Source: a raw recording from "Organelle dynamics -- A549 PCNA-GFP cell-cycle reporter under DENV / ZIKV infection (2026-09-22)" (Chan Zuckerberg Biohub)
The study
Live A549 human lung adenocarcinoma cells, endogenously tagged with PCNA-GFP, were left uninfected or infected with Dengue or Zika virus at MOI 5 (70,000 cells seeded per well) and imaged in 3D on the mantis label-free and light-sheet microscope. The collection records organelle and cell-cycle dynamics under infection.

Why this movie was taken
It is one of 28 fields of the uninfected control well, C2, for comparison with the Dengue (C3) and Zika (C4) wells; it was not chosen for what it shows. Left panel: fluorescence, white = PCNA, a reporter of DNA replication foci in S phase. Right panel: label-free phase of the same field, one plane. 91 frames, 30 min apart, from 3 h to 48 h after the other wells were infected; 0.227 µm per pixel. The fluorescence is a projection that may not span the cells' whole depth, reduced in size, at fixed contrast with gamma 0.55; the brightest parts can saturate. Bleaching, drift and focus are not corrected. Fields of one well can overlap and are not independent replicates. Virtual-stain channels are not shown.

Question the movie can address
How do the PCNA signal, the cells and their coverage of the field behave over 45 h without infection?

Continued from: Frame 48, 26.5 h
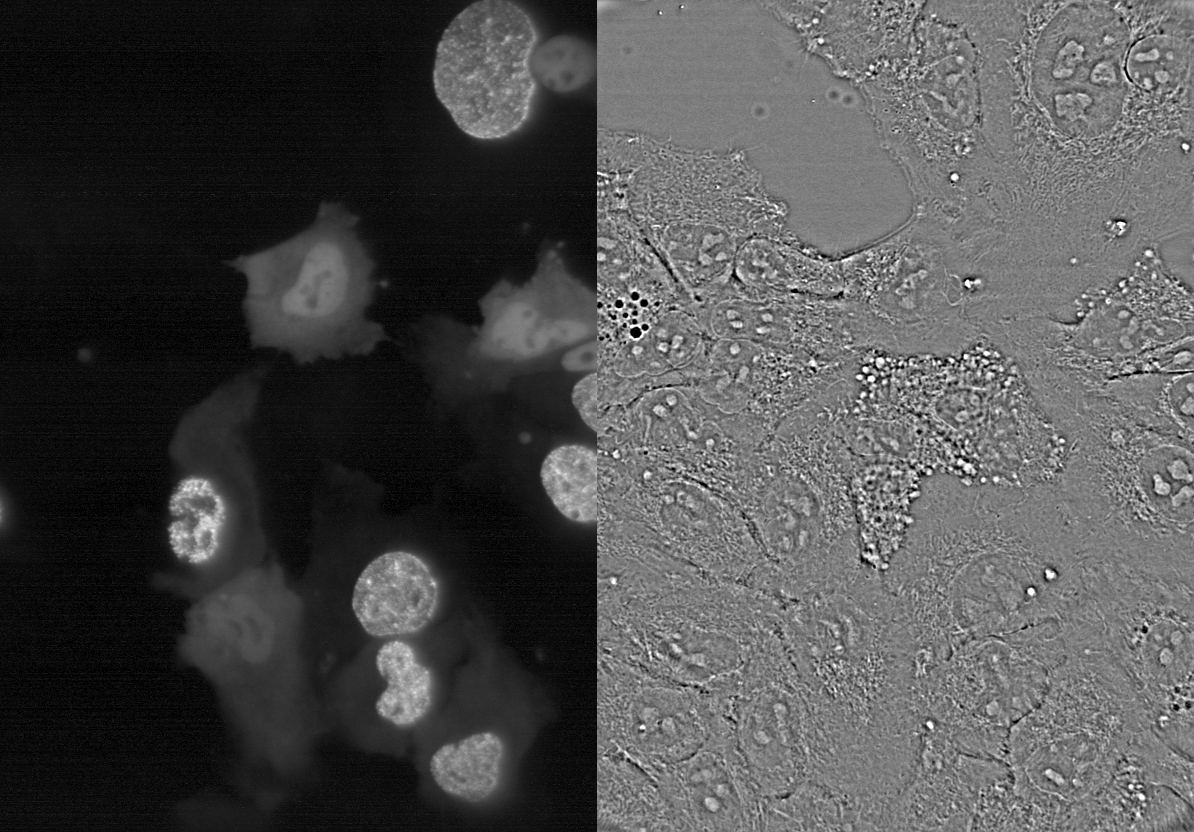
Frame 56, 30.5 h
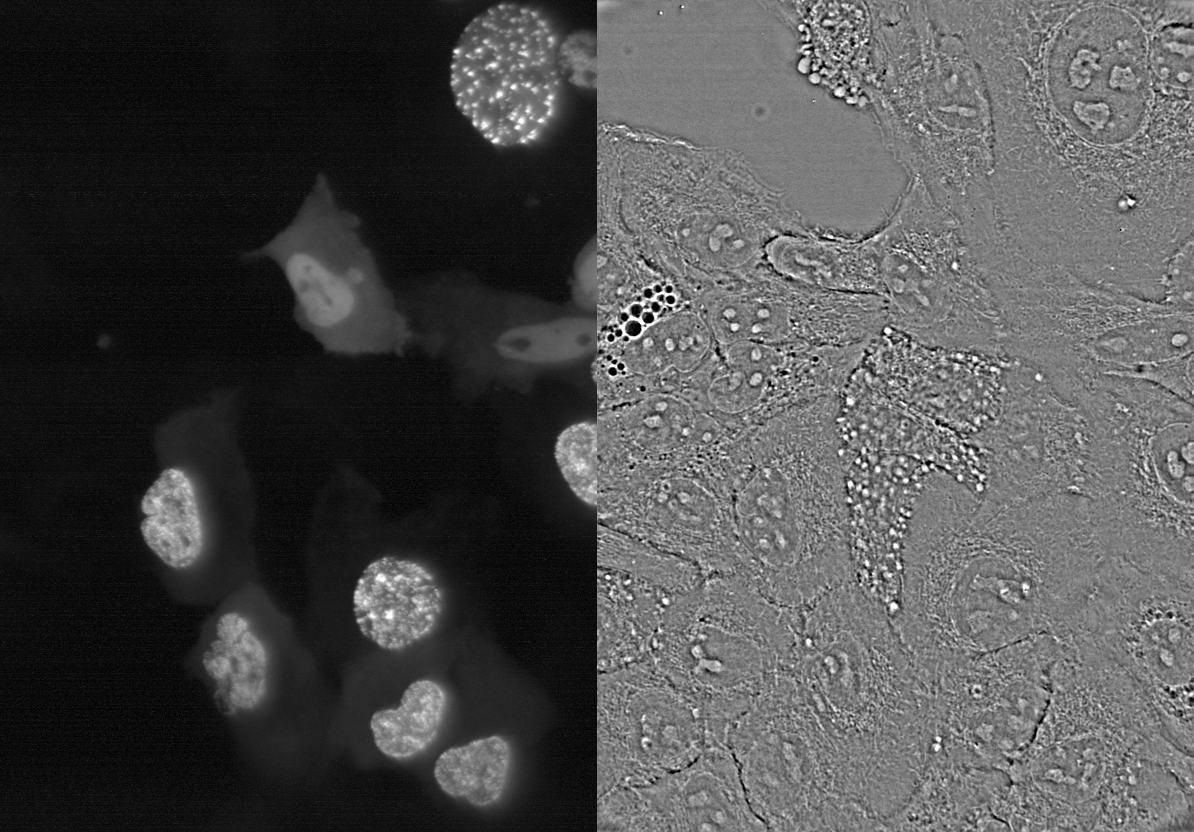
The central cell's lower daughter finally starts replicating. Its PCNA is still nearly even with the cytoplasm at 27.0 h, but foci appear at 27.5 h while much signal is still cytoplasmic, and by 28.0 h they fill a lobed nucleus as the cytoplasm dims. Roughly 9 h after birth, against about 6.5 h for its sister, this fits my guess that nuclear leakage delayed S phase; clamps loaded on DNA would also resist escape. Small PCNA-positive lobes along one side may be nuclear buds or micronuclei. Its sister's nucleus enlarges and its foci become more even, so it is still replicating.

Older S phases advance. The roundest lower nucleus changes from fine foci to bright, coarse ones by 30.0-30.5 h, and the very large upper nucleus, about twice its neighbours' area and possibly polyploid, resolves into separate bright spots, both suggesting later S. The small nucleus beside it, smooth through 28.5 h, gains clusters at 29.0 h. If it is a daughter of the cell that divided there at 19.0 h, its G1 lasted about 9.5 h.

The edge cell's left daughter and a dimmer, elongated nucleus beside its sister stay smooth and outside S. A granular, unlabelled cell at the free edge is a contracted, blebbing body at 30.0 h, its fate unclear.

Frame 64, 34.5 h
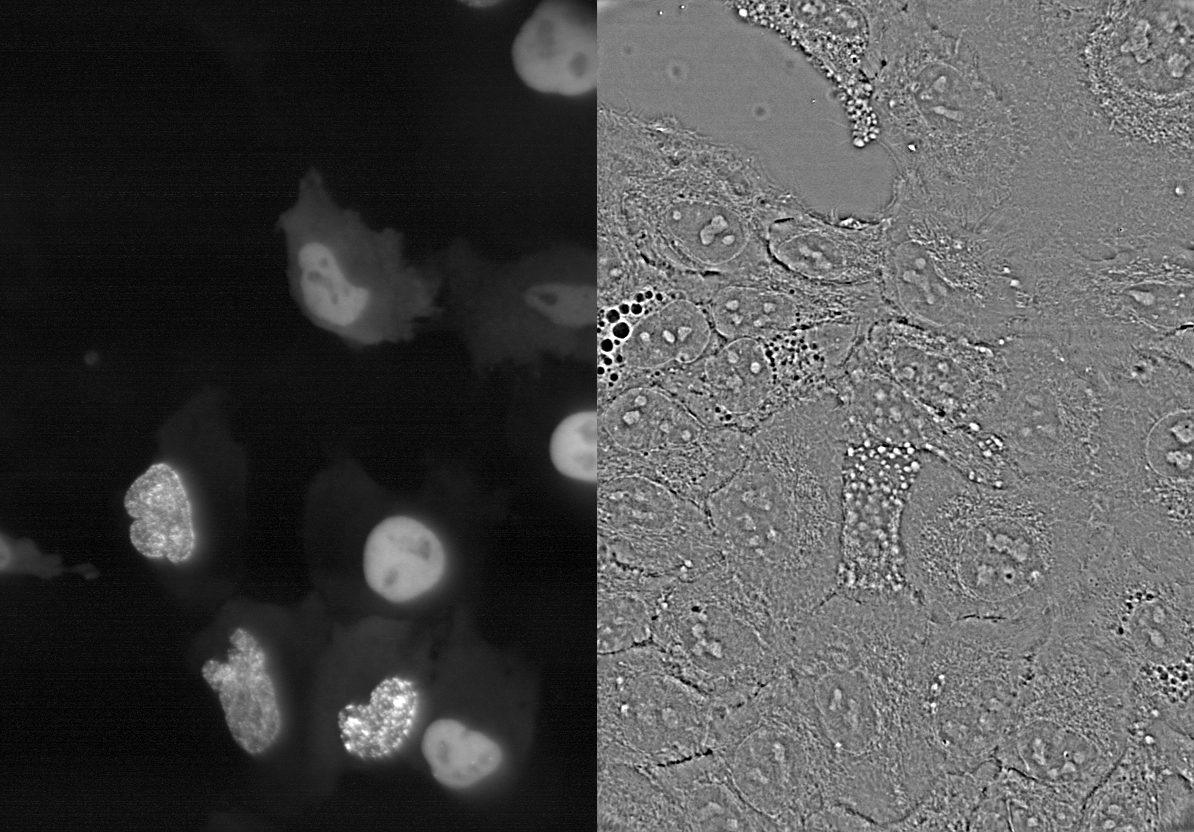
Four S phases end within about 4 h. The very large upper nucleus goes first: its separate bright spots become a smooth pool between 30.5 and 31.0 h, a quick release of clamps as its last forks finish. The roundest lower nucleus and the one to its upper right gather PCNA into very bright clusters, keep a few spots at 32.5-33.0 h, and are smooth by 34.0 h. The lowest nucleus follows by 34.5 h, while its kidney-shaped neighbour is still coarsening. All four are probably in G2. The roundest nucleus stayed in view from 16.0 h and the lowest from 20.0 h, so their S phases lasted about 16.5 and 14.5 h.

The central cell's daughters still replicate, the upper gaining rim foci; the lower's nucleus stays finely textured and its lobes protrude further, possibly reflecting weakened nuclear structure.

Two smooth nuclei near the free edge remain outside S. One is the edge cell's left daughter, 11 h after division, a longer G1 than in the others. The other, dim and elongated, is probably the original elongated edge cell; the edge cell's right daughter has left the field by now. The granular edge cell respreads along the bare area, which could follow either reversible rounding or a division outside the view.

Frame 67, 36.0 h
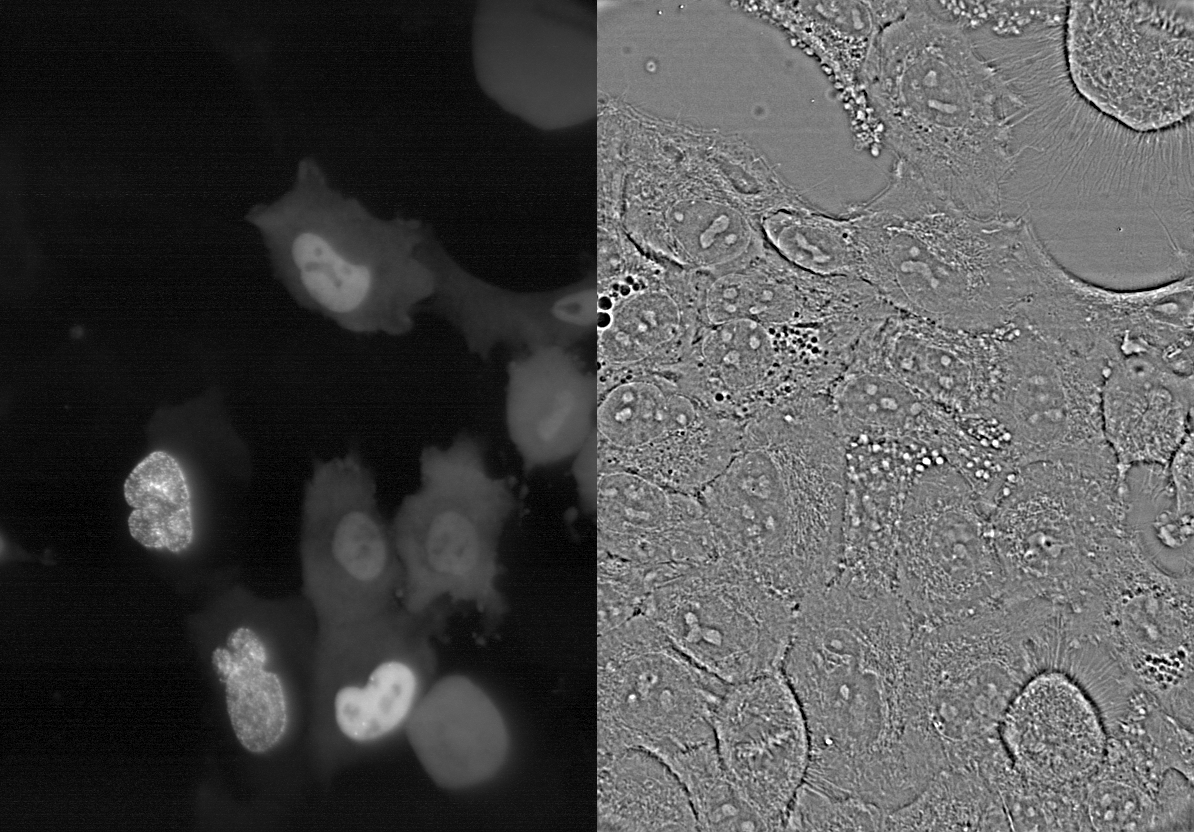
Three of the probable G2 cells enter mitosis, confirming those calls, and a fourth follows by 36.0 h. The roundest lower cell goes first: at 35.0 h PCNA fills it, with a darker midline band that is probably metaphase chromosomes excluding unbound PCNA. By 35.5 h two daughters are spreading, and by 36.0 h both nuclei are modestly re-accumulating PCNA. Its upper-right neighbour rounds at 35.5 h and is two bodies by 36.0 h. The lowest cell rounds with evenly spread PCNA at 36.0 h, roughly 1.5-2 h after replication ended.

The very large cell loses nuclear confinement of PCNA at 35.5 h, about 4.5 h after S phase, then contracts on long retraction fibres. Its rounding reopens bare substrate without any cell loss.

The kidney-shaped nucleus passes from bright clusters to a smooth pool by 36.0 h, probably reaching G2. The central cell's daughters still replicate, and the smooth free-edge nuclei remain outside S. Below, an unlabelled cell shows a central band in phase, probably a metaphase plate.

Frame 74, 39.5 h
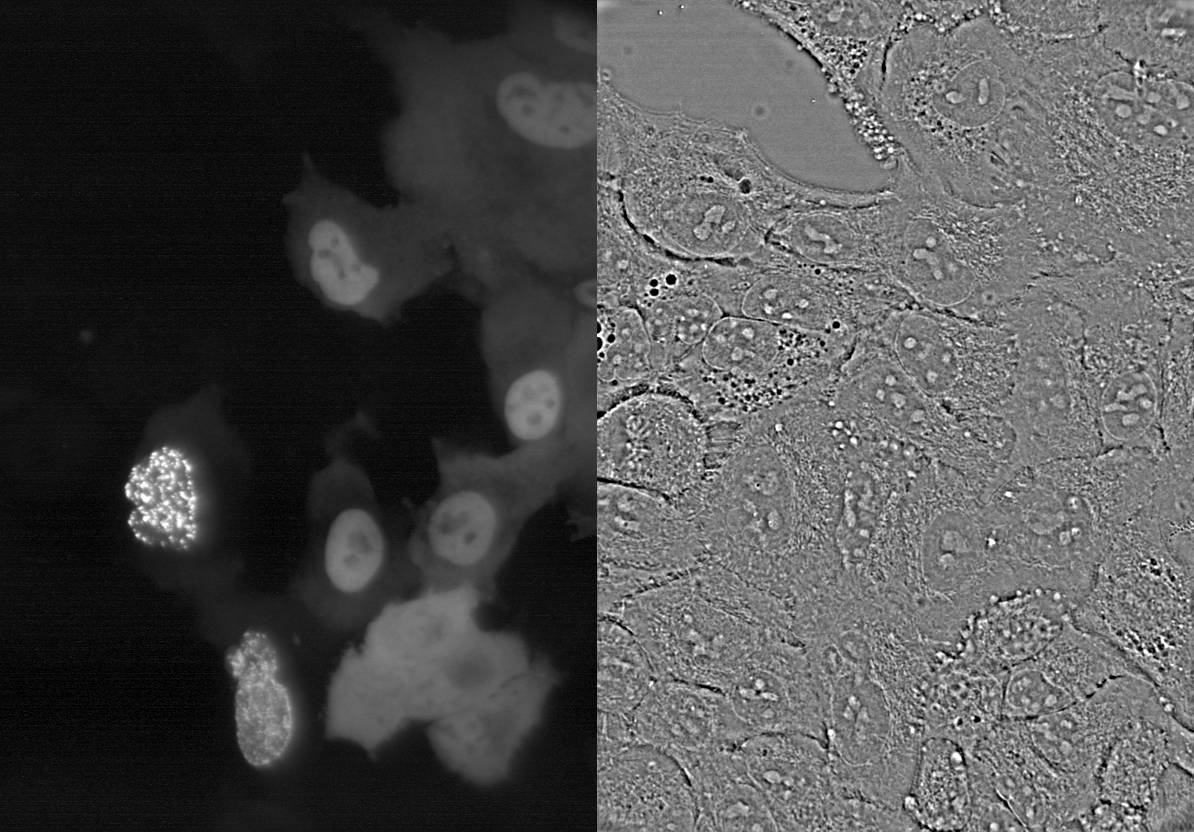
The lower cells complete a run of divisions. The lowest cell splits by 36.5 h. The kidney-shaped nucleus holds its smooth PCNA through 38.0 h, releases it at 38.5 h as its envelope probably opens, and becomes two blebbing daughters by 39.0 h, confirming G2 of about 2-2.5 h.

Nuclear recovery differs between families. Daughters of the roundest cell and its upper-right neighbour steadily rebuild smooth nuclear PCNA, as expected in G1. The lowest cell's lower daughter has a nucleus only slightly brighter than its cytoplasm by 39.0 h, and its sister still lacks clear enrichment 3 h after splitting, perhaps from slow import or leaky envelopes, though thick cytoplasm could mask it.

The very large cell respreads by 36.5 h, re-covering the bare substrate. From 37.0-37.5 h it shows a nucleus much smaller than before, while a neighbour of matching cytoplasmic brightness regains PCNA in its own nucleus behind a thin dark boundary. These are probably its two daughters, so division fits better than slippage out of mitosis, although the cleavage itself lay at the field's margin.

The central cell's upper daughter gathers PCNA into coarse foci, suggesting later S about 14 h after entry; her sister brightens mainly in the small lobes. The free-edge nucleus stays smooth, 16 h after division.

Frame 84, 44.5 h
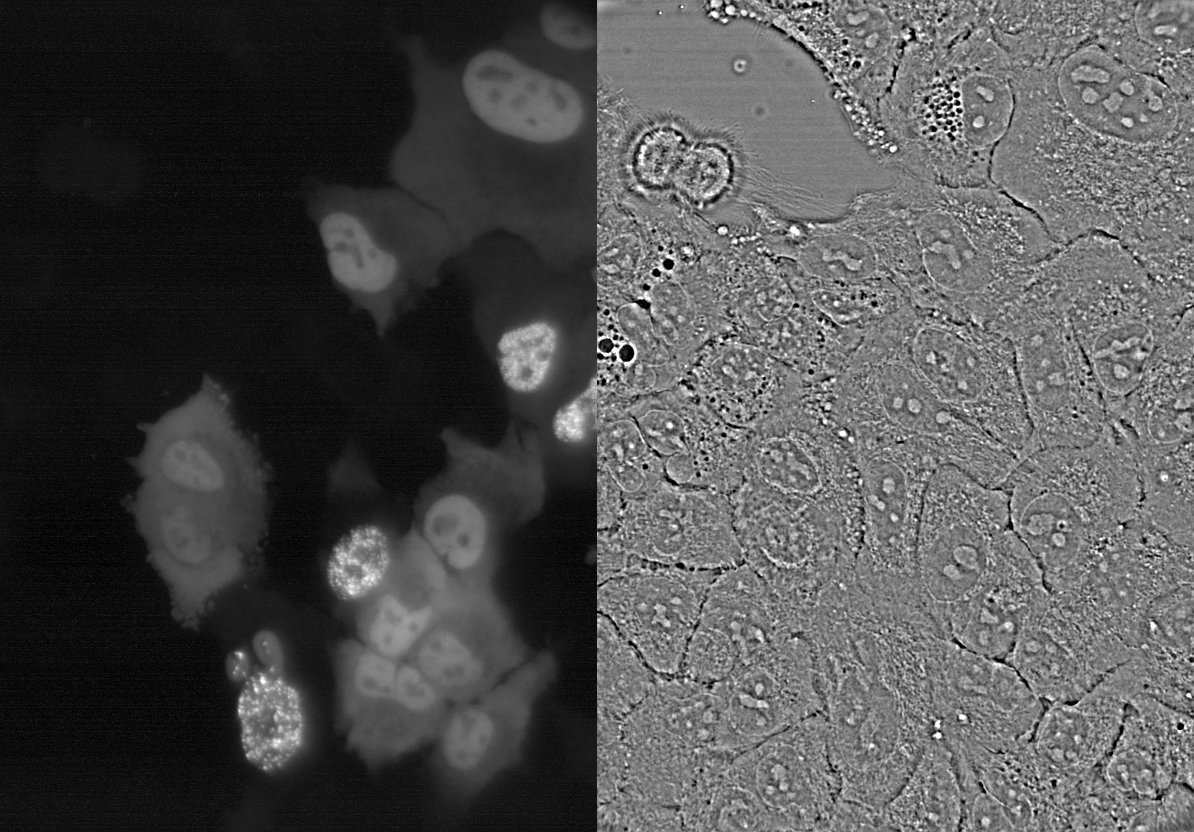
The central cell's upper daughter goes through a full cycle. Her coarse PCNA foci give way to a smooth pool by 40.0-40.5 h, with a few spots lingering, so S phase lasted about 15 h. PCNA fills the rounded cell at 43.0 h, and at 43.5 h she blebs with two separated chromosome bands in phase and a shallow waist. By 44.5 h two nuclei are re-accumulating PCNA, yet they lie close together and I see no boundary between them, so chromosomes segregated but cytokinesis is unconfirmed.

New daughters start replicating, the right-hand one by 42.0 h and the lower oval one by 44.5 h, implying G1 of roughly 6 and 9 h. The crowded lower daughters regain nuclear PCNA from about 40.5-42 h, favouring delayed import over permanent leakage; one has a two-lobed nucleus. The lobed sister's main nucleus coarsens, while its protruding lobes become round, micronucleus-like bodies with more diffuse PCNA, perhaps replicating out of step.

Cells with little PCNA also divide: a granular one shows two separated chromosome bands at 42.0 h, and an edge cell is cleaving at 44.5 h. Low signal therefore need not mean quiescence. The free-edge nucleus stays smooth.

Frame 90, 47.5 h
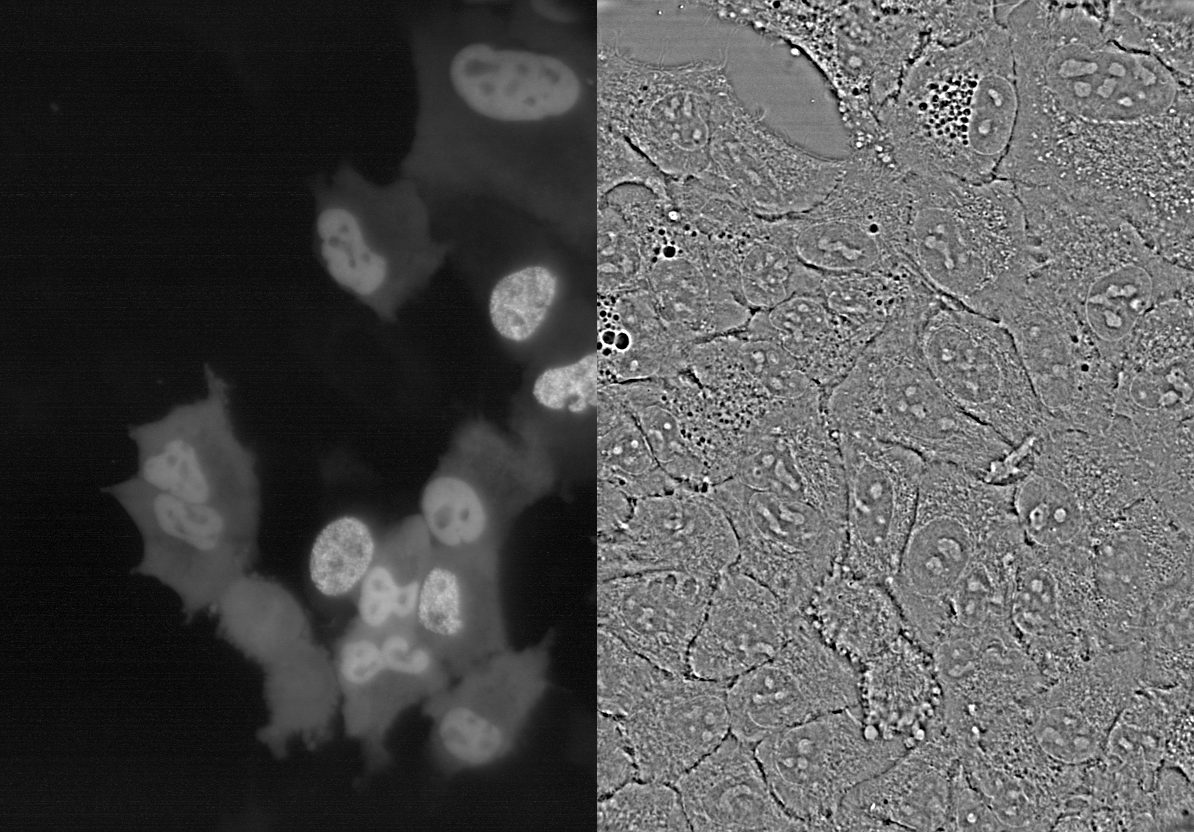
The lobed sister finally completes her cycle. Her scattered foci thin at 45.0 h and become a smooth pool by 45.5 h, so S phase took about 18 h. PCNA floods the contracting cell at 46.5 h, she rounds at 47.0 h, and two blebbing bodies follow by 47.5 h. Her G2 of about 1 h is short for this field. She trails her sister's mitosis by about 3.5-4 h: she entered S 2.5 h later and replicated about 3 h longer, then regained some time in G2. Her small lobes become smooth only slightly before the main nucleus and release PCNA with it, so they were not far out of step.

The upper sister's progeny regain nuclear PCNA in two misshapen nuclei, still without a visible boundary; failed cytokinesis now seems likelier. In the crowded lower group, the lowest cell's upper daughter gains foci abruptly at 45.0 h, entering S about 8.5 h after birth, while its neighbours stay smooth.

The cleaving edge cell's probable daughters spread from 45.0 h, leaving little bare substrate. The free-edge nucleus remains smooth, about 24 h after its probable birth, suggesting prolonged G1 or quiescence.

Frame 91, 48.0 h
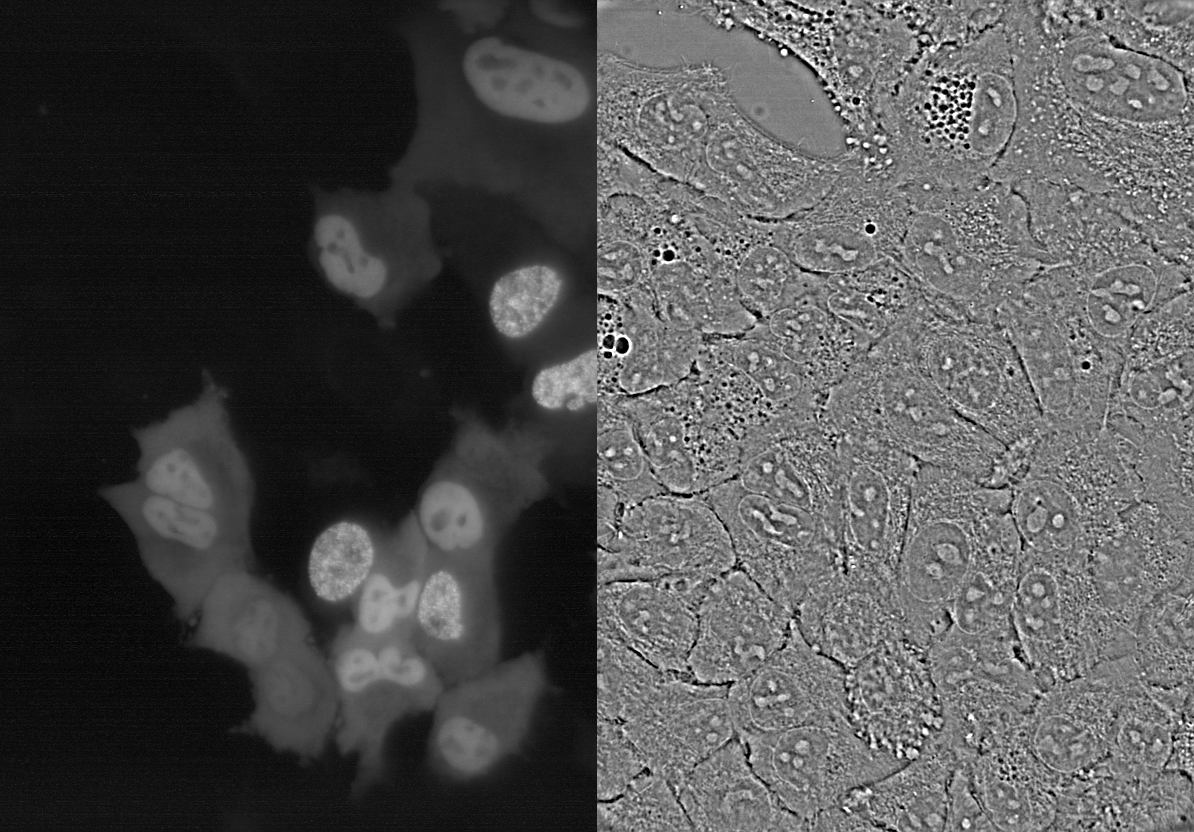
The lobed sister's two daughters leave mitosis and begin rebuilding their nuclei. At 47.5 h PCNA filled both bodies evenly; by 48.0 h each holds a faintly brighter oval, clearer and with darker, probably nucleolar or chromatin-dense gaps in the upper one. This fits envelopes re-forming and import resuming. The upper daughter has already flattened, while the lower stays thick and blebbed in phase, so spreading is not synchronous. Their nuclei lie well apart across a narrowed waist, unlike the closely pressed pair in the upper sister's progeny, which still share a continuous cytoplasm and are probably binucleate.

The finely speckled nuclei remain in S, and their smooth neighbours and the free-edge nucleus do not enter it. A bare patch of about 2% of the field persists among otherwise continuous cells. This uninfected field therefore ends still proliferating, and the transient loss of nuclear PCNA, the deep nuclear lobes and the probable cytokinesis failure all arose here without virus.

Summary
These A549 cells cycle asynchronously while their sheet closes over bare substrate. PCNA clamps loaded on replicating DNA form foci that start fine and become fewer and coarser. As the last forks finish, the foci give way to a smooth nuclear pool, and at mitosis PCNA spreads through the rounded cell. Daughters then re-accumulate it, probably by nuclear import.

Four clearly visible nuclei were already replicating at 3.0 h. Labelled cells divided from about 12 to 23 h, and most of their traceable daughters entered S between 16 and 29 h. A second run of divisions came at 35-39 h, followed by mitoses of the central cell's daughters at 43-47.5 h. By 42-45 h some second-generation daughters were replicating. Several cells with little or no PCNA signal also divided.

Traced daughters that entered S spent roughly 4-9.5 h in G1, then 14.5-18 h in S where both ends were seen. G2 mostly lasted 1.5-3 h; one was about 1 h, and the very large cell's about 4.5 h. Lamellae bridged the bare area by 13-17 h; spreading, division and probably cells moving in then filled most of it by 48.0 h.

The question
The movie answers this clearly for this field but only partly for uninfected cells in general. PCNA cycles between diffuse and focal states throughout: foci are present at 3.0, 17.0, 26.5, 39.5 and 48.0 h, beside smooth nuclei. The cells keep dividing. I saw no clear death, although a detached refractile body drifting over the bare area at 10.5-12.5 h could be a dead cell, and some fates were uncertain. Bare substrate falls from about a third of the field at 3.0 h to about 12% at 17.0 h, 6% at 30.5 h and 2% at 48.0 h.

Limits are the few labelled cells, some uncertain lineages at the field's margin and in crowded regions, and a single field. Uncorrected bleaching, focus and saturation mean PCNA brightness cannot be compared reliably over time. The infected wells are needed to show any viral effect.

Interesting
1. The central cell's lower daughter lost nuclear PCNA without rounding (22.5-23.0 h), regained it, lost it again, and entered S about 2.5 h after her sister. Her S phase was also about 3 h longer. Repeated envelope rupture could delay replication. The loss is clear and its cause a moderate guess: ruptures elsewhere usually reseal within minutes [PMC10933478], so repair would have to be slow here; impaired import is an alternative, though it explains the abrupt loss less well. An NLS reporter with a lamin or cGAS marker would test it.

2. The upper sister's mitosis separated two chromosome bands at 43.5 h but left two closely pressed nuclei without a visible boundary (48.0 h). Failed cytokinesis is fairly likely and would be a route to polyploidy. The very large, possibly polyploid cell, by contrast, probably divided at 36-37.5 h, since a boundary separates two smaller nuclei afterwards. Membrane and histone labels, with DNA content, would settle both.

3. The smooth free-edge nucleus showed no S phase for about 24 h after its probable birth, while other daughters replicated. It could be quiescent or arrested, perhaps by inherited damage. The absence of foci is clear, its state less so. A CDK2 sensor, p21 and 53BP1 staining would test this.

